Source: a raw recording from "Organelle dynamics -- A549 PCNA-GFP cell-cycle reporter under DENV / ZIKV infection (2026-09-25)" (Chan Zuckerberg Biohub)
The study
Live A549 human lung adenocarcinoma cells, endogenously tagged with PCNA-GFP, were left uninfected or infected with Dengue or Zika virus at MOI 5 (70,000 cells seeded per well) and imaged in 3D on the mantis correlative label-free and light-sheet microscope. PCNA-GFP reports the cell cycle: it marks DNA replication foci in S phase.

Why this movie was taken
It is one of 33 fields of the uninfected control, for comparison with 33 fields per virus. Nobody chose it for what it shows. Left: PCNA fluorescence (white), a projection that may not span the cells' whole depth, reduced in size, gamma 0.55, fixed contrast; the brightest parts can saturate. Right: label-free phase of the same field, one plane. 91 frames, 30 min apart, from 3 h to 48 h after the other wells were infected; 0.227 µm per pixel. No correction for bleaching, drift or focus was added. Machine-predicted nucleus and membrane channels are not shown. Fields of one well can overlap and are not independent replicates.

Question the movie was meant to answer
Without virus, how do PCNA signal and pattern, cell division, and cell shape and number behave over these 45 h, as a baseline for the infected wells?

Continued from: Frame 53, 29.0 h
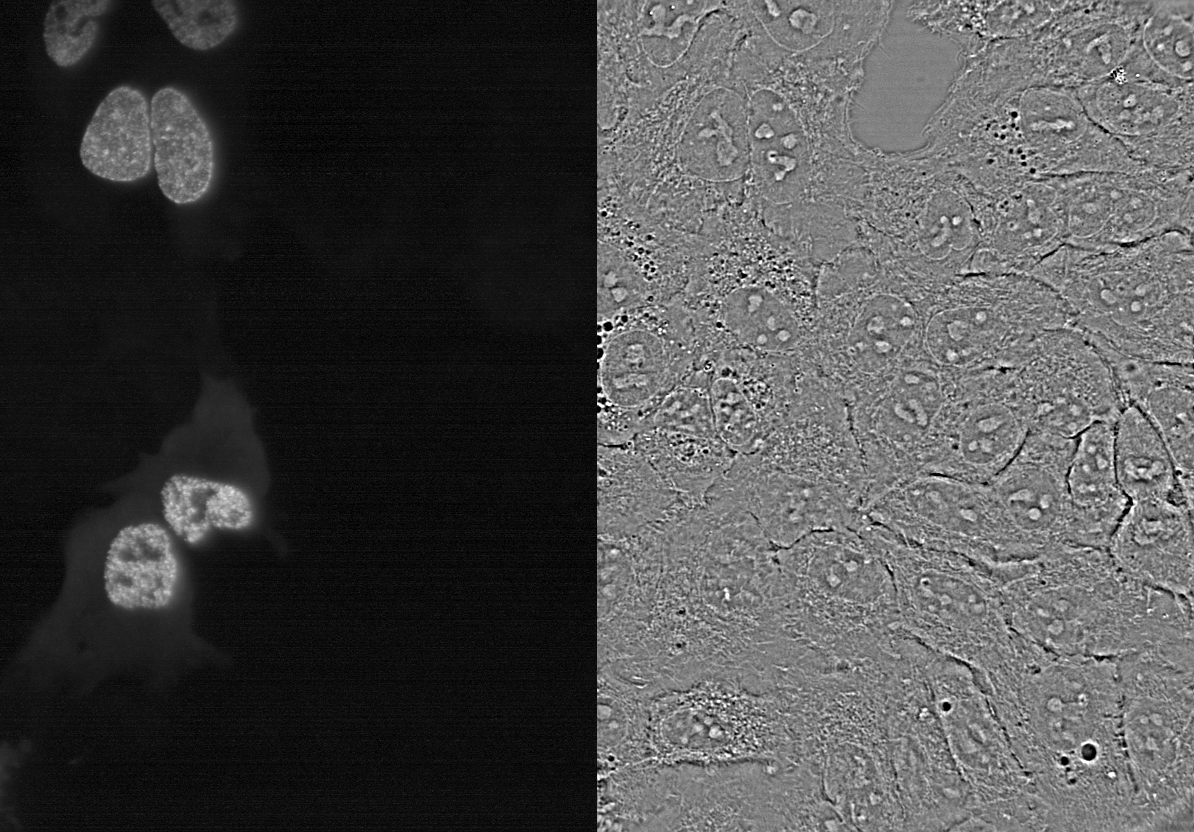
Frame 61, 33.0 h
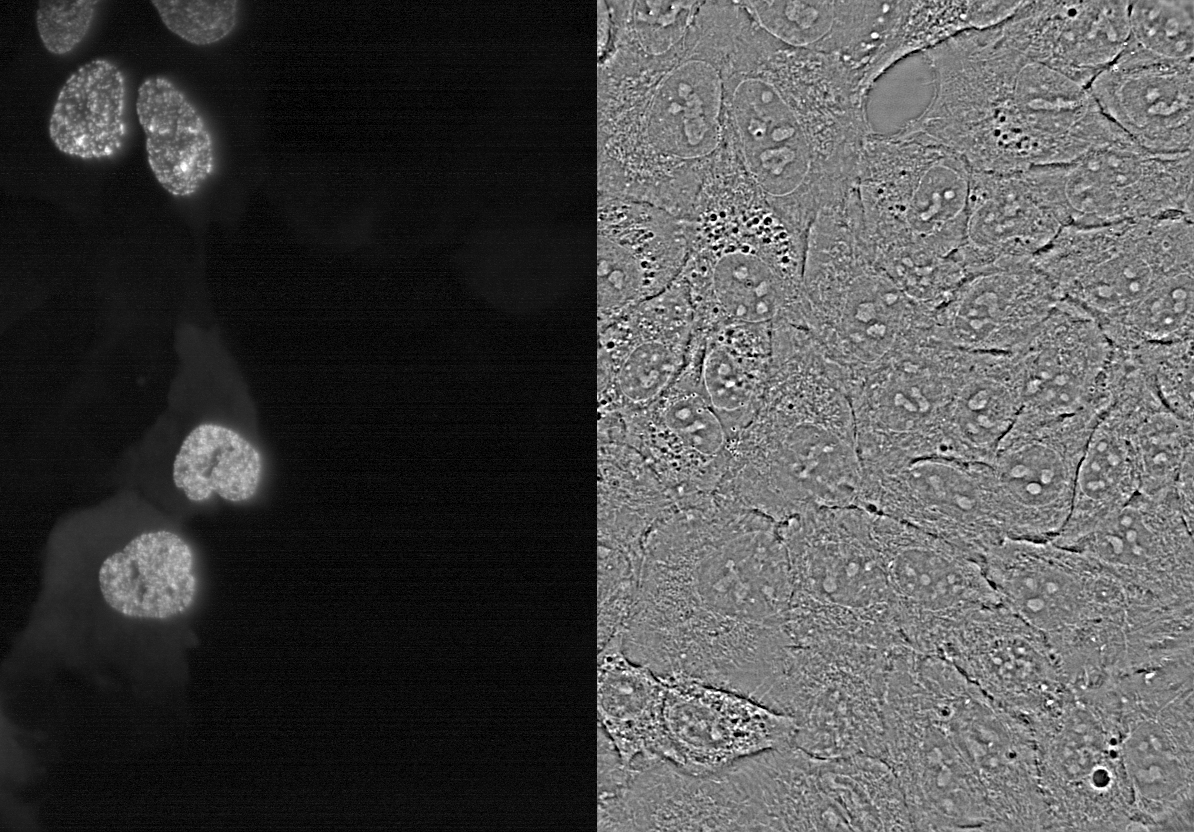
The older tagged sisters switch to late S phase almost together. Their PCNA is still mostly fine-grained at 30.5 h, brightens along the nuclear rim around 31 to 31.5 h, and has gathered into large internal and peripheral clumps by 32.5 to 33.0 h. This is 11 to 13 h after they began replicating, close to the timing in the earlier tagged cell, and probably reflects forks concentrating in late-replicating heterochromatin. Neither has finished.

The younger sisters, about 5 h into S, keep many fine foci while their nucleolar voids shrink. The formerly lobed nucleus compacts to a shallow notch, so its deformation continues to relax during replication. Both sister pairs also move apart.

Unlabelled cells keep proliferating: one is round on retraction fibres at 30.0 h, a blebbing pair at 30.5 h and flat at 31.0 h, and another cluster at 31.0 h flattens within half an hour, probably as new daughters. The cell carrying the large droplet, with one nucleus at 31.0 h, retracts on fibres at 31.5 h; by 33.0 h two flat daughters with small, newly formed nucleoli have replaced it, and one of them keeps the droplet. Bordering cells shrink the upper gap to a small remnant.

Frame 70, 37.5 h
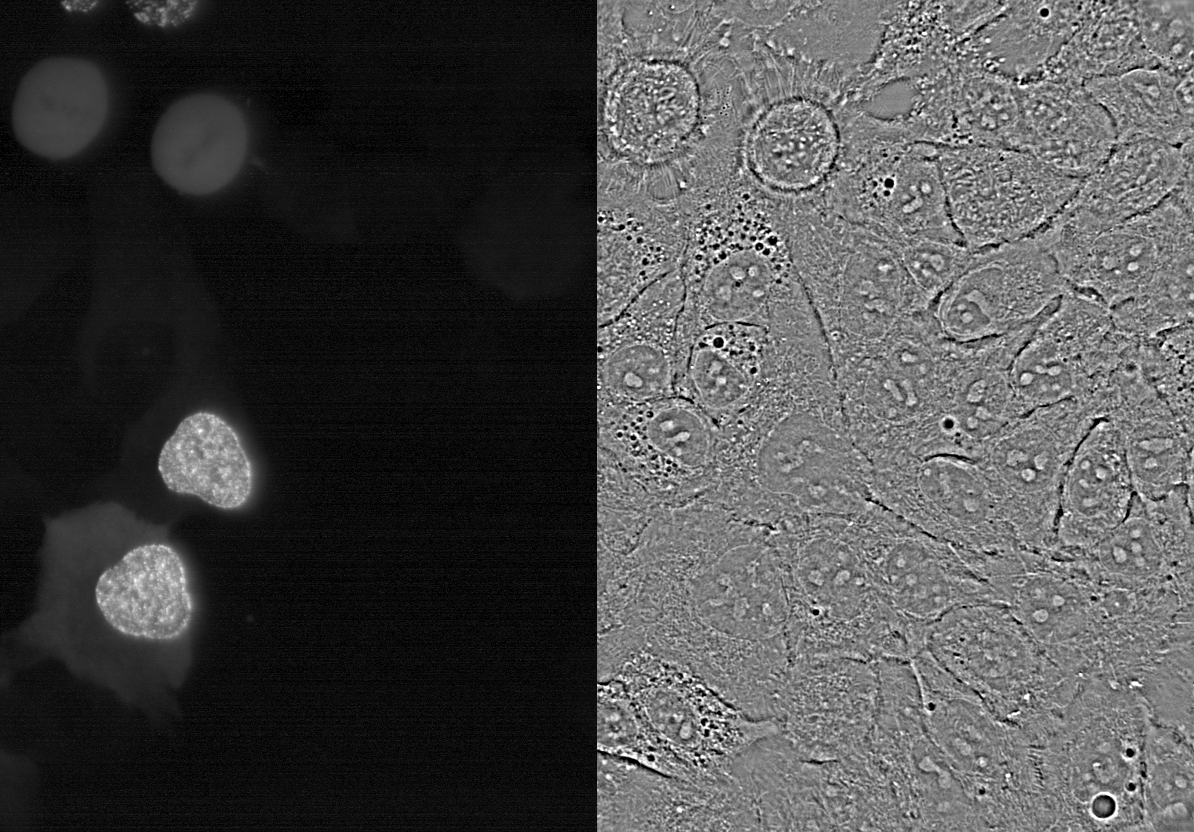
The older tagged sisters finish S phase and enter mitosis together. Their PCNA collapses into fewer, brighter foci, then disperses: one nucleus is smooth by 34.5 h, while the other still has large foci then and only a few rim spots at 35.0 h. The sister that started first, at 19.5 h, finishes last, so S took about 15.5 h in one and 14 h in the other. Both nuclei are intact at 37.0 h, but at 37.5 h both cells are round on retraction fibres with PCNA throughout, so their envelopes opened within half an hour. A faint darker band across them is probably condensed chromosomes excluding PCNA. G2 lasted about 2 to 3 h. Since these cells were born near 14.5 h, this single lineage directly gives a cycle of about 23 h, supporting my combined estimate.

The younger sisters, 9 to 10 h into S, gain PCNA along the nuclear rim as nucleolar voids fill, probably approaching late S. The once-lobed nucleus loses its notch. The uppermost pair shows coarse clumps at the field edge.

Unlabelled cells beside the gap remnant divide in a burst. One has thread-like condensed chromosomes at 36.0 h, retracts and blebs at 36.5 h and is two flat cells by 37.5 h; a neighbour contracts at 36.0 h and has flattened by 36.5 h, probably as daughters. Their rounding briefly re-exposes substrate before the gap shrinks further.

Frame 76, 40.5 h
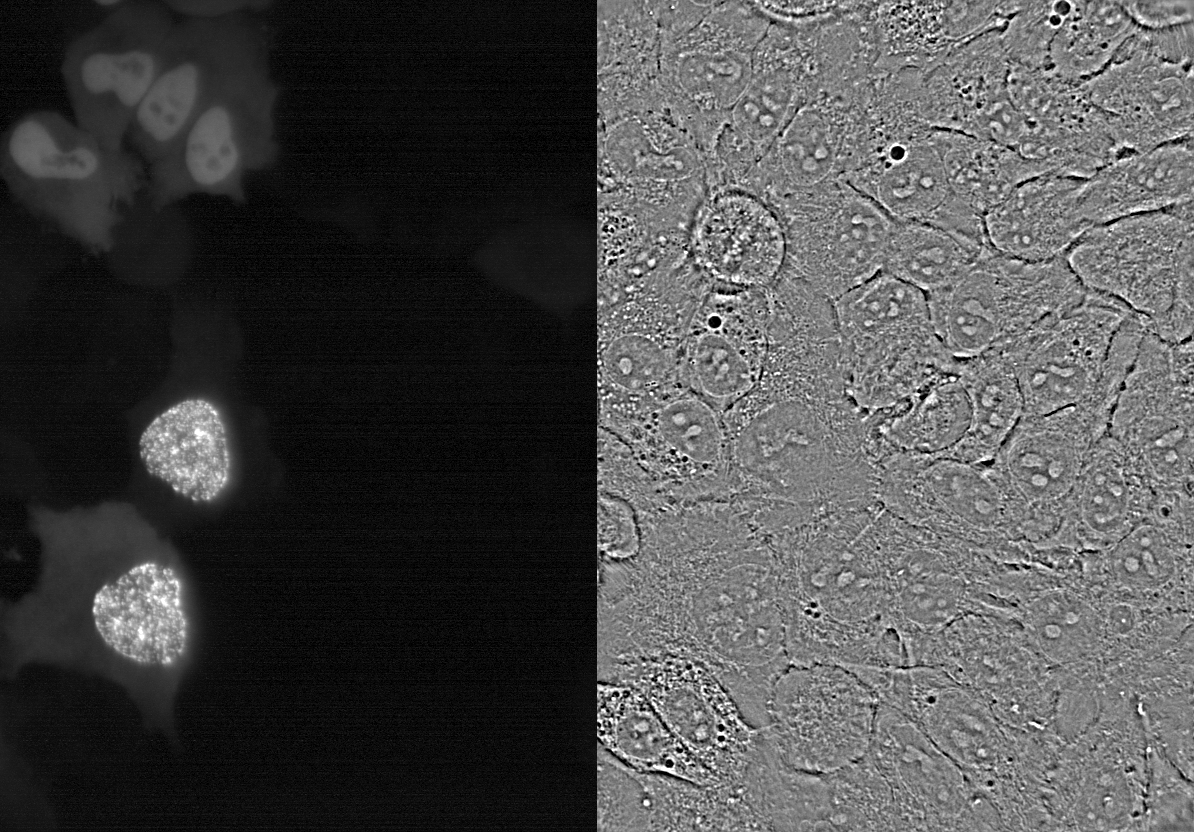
The older tagged sisters divide almost in step and rebuild four nuclei within an hour. By 38.0 h both are blebbing daughter pairs with PCNA still throughout, and by 38.5 h each daughter concentrates it in a nucleus, so envelopes have resealed and import has resumed. Dark nucleoli sharpen from 39.0 h, and no foci appear by 40.5 h, placing all four in G1. One nucleus bends around an elongated dark region and another is notched; as in the previous generation, this develops after mitosis and is probably mechanical.

The younger sisters, about 13 h into S, turn fine grains into larger, brighter clumps, especially from 39.5 h, the same late-S timing as their older relatives. The uppermost sisters finish S: one is smooth with a few rim spots at 38.5 h and the other by 39.0 h, after about 13.5 to 14.5 h. By 40.5 h one has PCNA throughout a rounded cell cut by the field edge, so its envelope has opened after a G2 of about 2 h.

A droplet-rich, almost PCNA-negative cell rounds on retraction fibres at 40.5 h, probably entering mitosis. Another is round with condensed chromosomes at 38.0 h and a pair at 38.5 h, and a cell rounded at 40.0 h is probably two flattening daughters half an hour later. Division thus continues in a crowded sheet whose last gap has closed.

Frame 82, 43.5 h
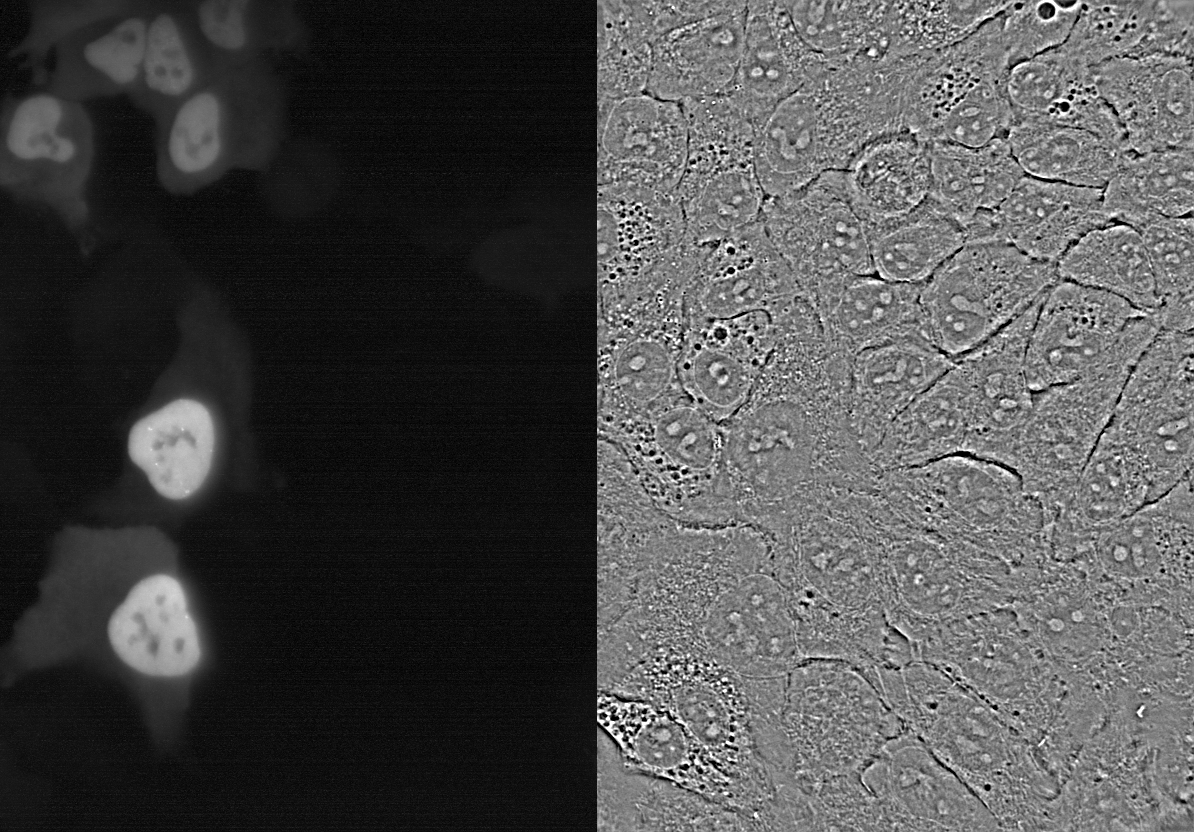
The younger tagged sisters finish copying their genomes half an hour apart and enter G2. Their PCNA foci become larger and fewer from 41.5 to 42.5 h. The lower nucleus, still clumped at 42.5 h, is nearly smooth at 43.0 h with a few tiny rim spots, and its sister does the same by 43.5 h. S phase therefore took about 15.5 h in each, at the long end of the 13.5 to 15.5 h of their relatives. Clamps are probably unloaded as the last late domains finish, returning PCNA to the nucleoplasm and leaving nucleoli as dark voids again.

Of the four newest daughters, three are smooth about 5 h after re-forming nuclei; the fourth turns faintly grainy at 43.5 h, perhaps its first replication sites. One nucleus stays folded around its dark region. At the field edge, the uppermost cell with PCNA throughout at 40.5 h blebs at 41.0 h, and a dim, smooth nucleus appears there by 41.5 h, so it has divided about 21 h after its own birth.

The droplet-rich cell rounded at 40.5 h is flat by 41.0 h, probably as two daughters. Another unlabelled cell has a central chromosome plate at 41.0 h and is a pair at 41.5 h, and one more rounds at 43.0 to 43.5 h, probably for mitosis, so crowding has not stopped cycling.

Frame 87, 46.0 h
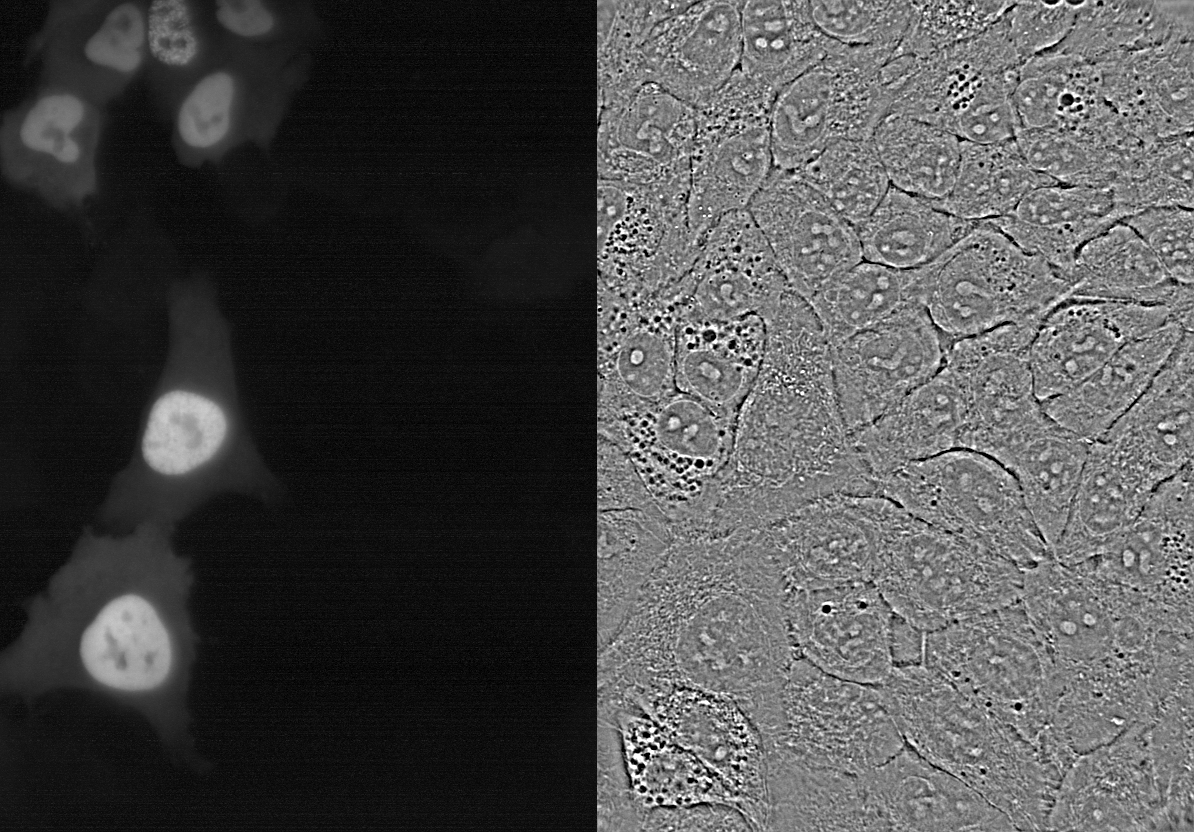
The upper of the two bright tagged sisters goes from G2 into probable prophase. Its last PCNA spots fade after 44.0 h and its nucleus stays smooth to 45.5 h. At 46.0 h it is rounder and mottled and its nucleoli are blurred, yet PCNA is still held inside an envelope. Chromosomes are probably condensing and excluding soluble PCNA as nucleoli disassemble; new S-phase foci so soon after replication are unlikely. Its G2 lasted about 2 h. The lower sister finished S first but remains smooth with clear nucleoli, so finishing first did not mean entering mitosis first.

One of the newest daughters is replicating: faintly grainy at 43.5 h, it is filled with foci at 44.0 h, after a G1 of about 5 to 5.5 h. The others are still smooth at 46.0 h, already slower than earlier pairs; crowding may contribute, but this is a guess.

Unlabelled cells keep dividing in the now continuous sheet: the one rounded at 43.5 h is two daughters by 44.0 to 44.5 h, another is round at 44.0 h and flat by 44.5 h, and a third, flat at 44.5 h, is a rounded pair on retraction fibres at 45.0 h and flat by 45.5 h.

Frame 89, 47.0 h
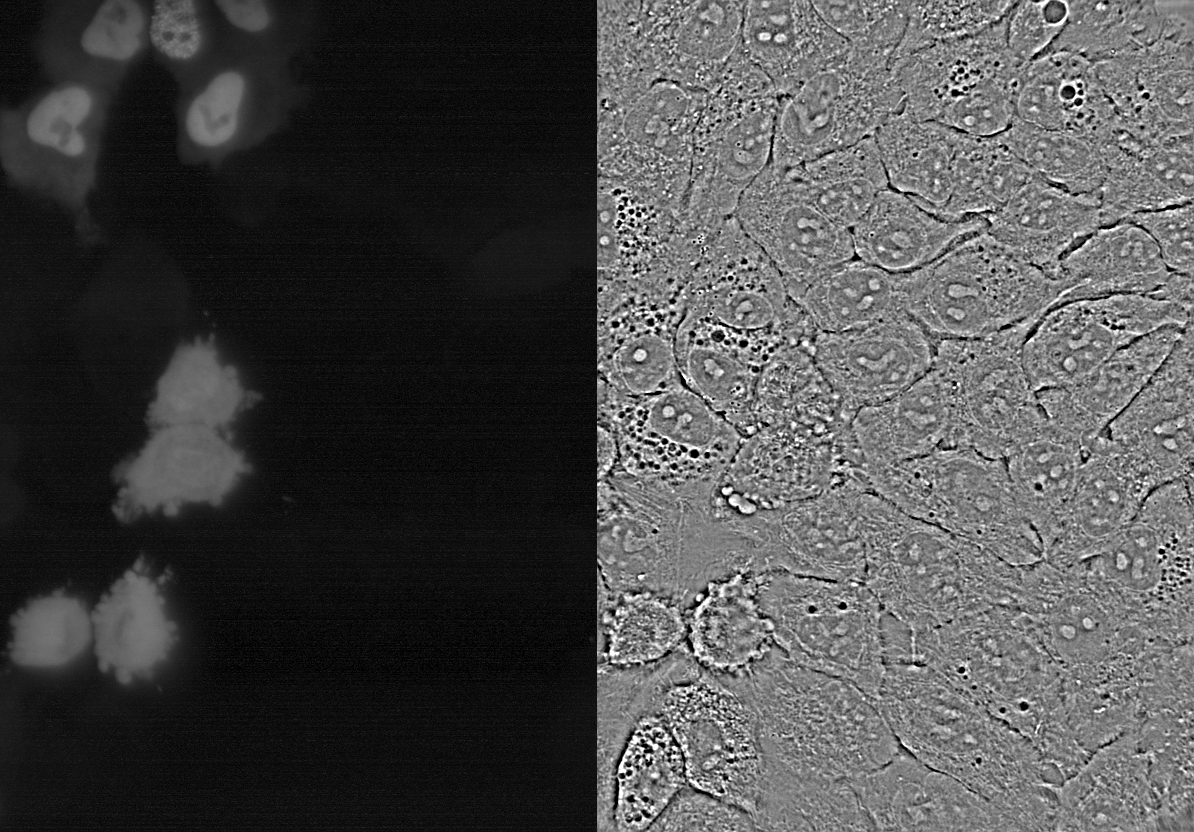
The two bright tagged sisters finish mitosis almost together, confirming that the mottled nucleus at 46.0 h was in prophase. By 46.5 h PCNA fills both cells, so both envelopes have opened. The upper cell is round, with a dark central band where a metaphase plate probably excludes PCNA. The lower is still contracting into a polygon on retraction fibres, so it lags slightly. It went from a smooth nucleus with clear nucleoli to an open envelope within half an hour, so its prophase was brief.

By 47.0 h each is a blebbing daughter pair. PCNA is not yet clearly concentrated in nuclei, so import has barely begun. The upper pair is flatter in phase, probably further into mitotic exit. Born near 23.0 h, these sisters took about 24 h to cycle, close to their relatives' 23 h.

Among the four daughters re-formed near 38.5 h, one keeps its foci while the others stay smooth after about 8.5 h, a longer G1 than in earlier pairs.

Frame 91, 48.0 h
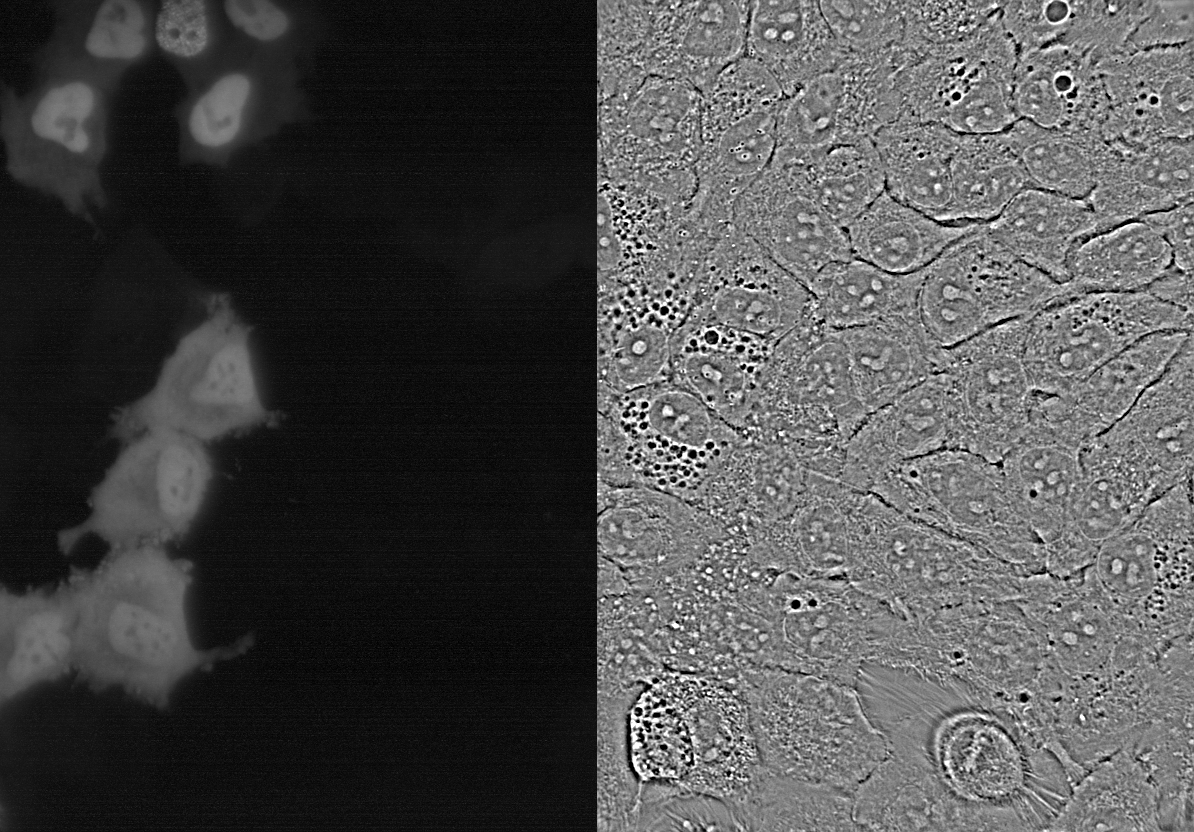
The last tagged divisions complete, and all four daughters enter G1. By 47.5 h each concentrates PCNA in a nucleus, so the envelopes have resealed and import has resumed within half an hour. The nuclei are still only modestly brighter than the cytoplasm, so import is unfinished. By 48.0 h their nuclei hold several small dark voids, unlike the few large ones in older G1 nuclei; these are probably young nucleoli that will later fuse. Blebbing subsides as the daughters flatten and extend processes, so they are re-attaching normally.

One older relative still replicates about 4 h after starting, while its smooth relatives remain in G1 about 9.5 h after re-forming nuclei.

An unlabelled cell, flat at 47.5 h, is round on retraction fibres at 48.0 h, with a central band that is probably its metaphase plate.

The uninfected baseline in this field is therefore sustained cycling (about 21 to 24 h in the three lineages followed), rapid re-spreading after division and closure of the sheet, with substrate bared only briefly where a cell rounds up.

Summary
A549 cells spread, copy their DNA and divide out of step, and PCNA reports each stage in the tagged minority. PCNA is smooth in G1 and G2. It loads as fine foci in early S phase and gathers at the nuclear rim and in large clumps in late S. It fills the cell when the nuclear envelope opens, then is re-imported into daughter nuclei within about an hour.

Three tagged founders divided near 14.5, 20 and 23 h. Their descendants divided again near 38, 41 and 47 h (in the second lineage one cell was seen to divide, at the field edge), giving cycles of about 23, 21 and 24 h. G1 usually took 4.5 to 6 h, S phase 13.5 to 15.5 h and G2 about 2 to 3 h. Sisters usually started S half an hour to an hour apart. Rounding, division and re-spreading took one to two hours. Unlabelled cells divided throughout, often several close together. Spreading and division together turned a sheet with about a quarter of the field empty at 3.0 h into one closed by about 39 h, and a cell was still in probable metaphase at 48.0 h.

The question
This movie answers it partly. PCNA pattern and division are clear for a few cells: early S foci at 3.0 h, coarse late foci at 17.5 h, G1 sisters at 17.5 h, smooth G2-like nuclei at 43.5 h and new daughters at 48.0 h. Cells rounded only briefly for mitosis, then flattened. Phase shows more, tightly packed nuclei by 48.0 h, and I identified no clear cell death.

The limits are few tagged lineages, related cells, edge losses and no count. PCNA brightness mixes expression, dilution at rounding, bleaching and projection depth, so pattern is the safer baseline. One field cannot give well-wide rates or show any viral effect.

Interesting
1. S phase is long and G1 becomes uneven. S took 13.5 to 15.5 h, about twice the 7.2 h reported with a PCNA chromobody in HeLa (PMC3447815). Earlier pairs left G1 after 4.5 to 6 h, but of four daughters re-formed near 38.5 h, one started at about 5 h and the others were still smooth 9.5 h later. Their PCNA did not fade, unlike in the quiescence described in RPE-1 cells (PMC5464964). Crowding is not required: in another control field of this well, with wide gaps, three tagged daughters stayed smooth for about 20 h. Replication stress is a candidate, perhaps from light or the tag, since it can hold A549 daughters in p21-dependent quiescence (PMC11876327). Confidence is moderate for the timing and low for the cause. Test by varying density and light dose with p21 and CDK2 reporters.

2. Some nuclei fold after mitosis and partly recover: one was lobed by 25 to 26 h, still bent at 29.0 h and without its notch by 37.5 h, yet it replicated. This probably reflects mechanical deformation. Confidence is moderate. Test with lamin and chromosome labels while inhibiting actomyosin or microtubules.

3. Droplet-rich cells divide, and one seemed to pass most of its large droplets to one daughter near 5.5 h; near 32 h another left its single large droplet in one daughter. Unequal inheritance could create metabolic variation and confuse infection readouts. Confidence is moderate for division and low for inequality and identity. Test with lipid and lysosome dyes in 3D lineage tracking.

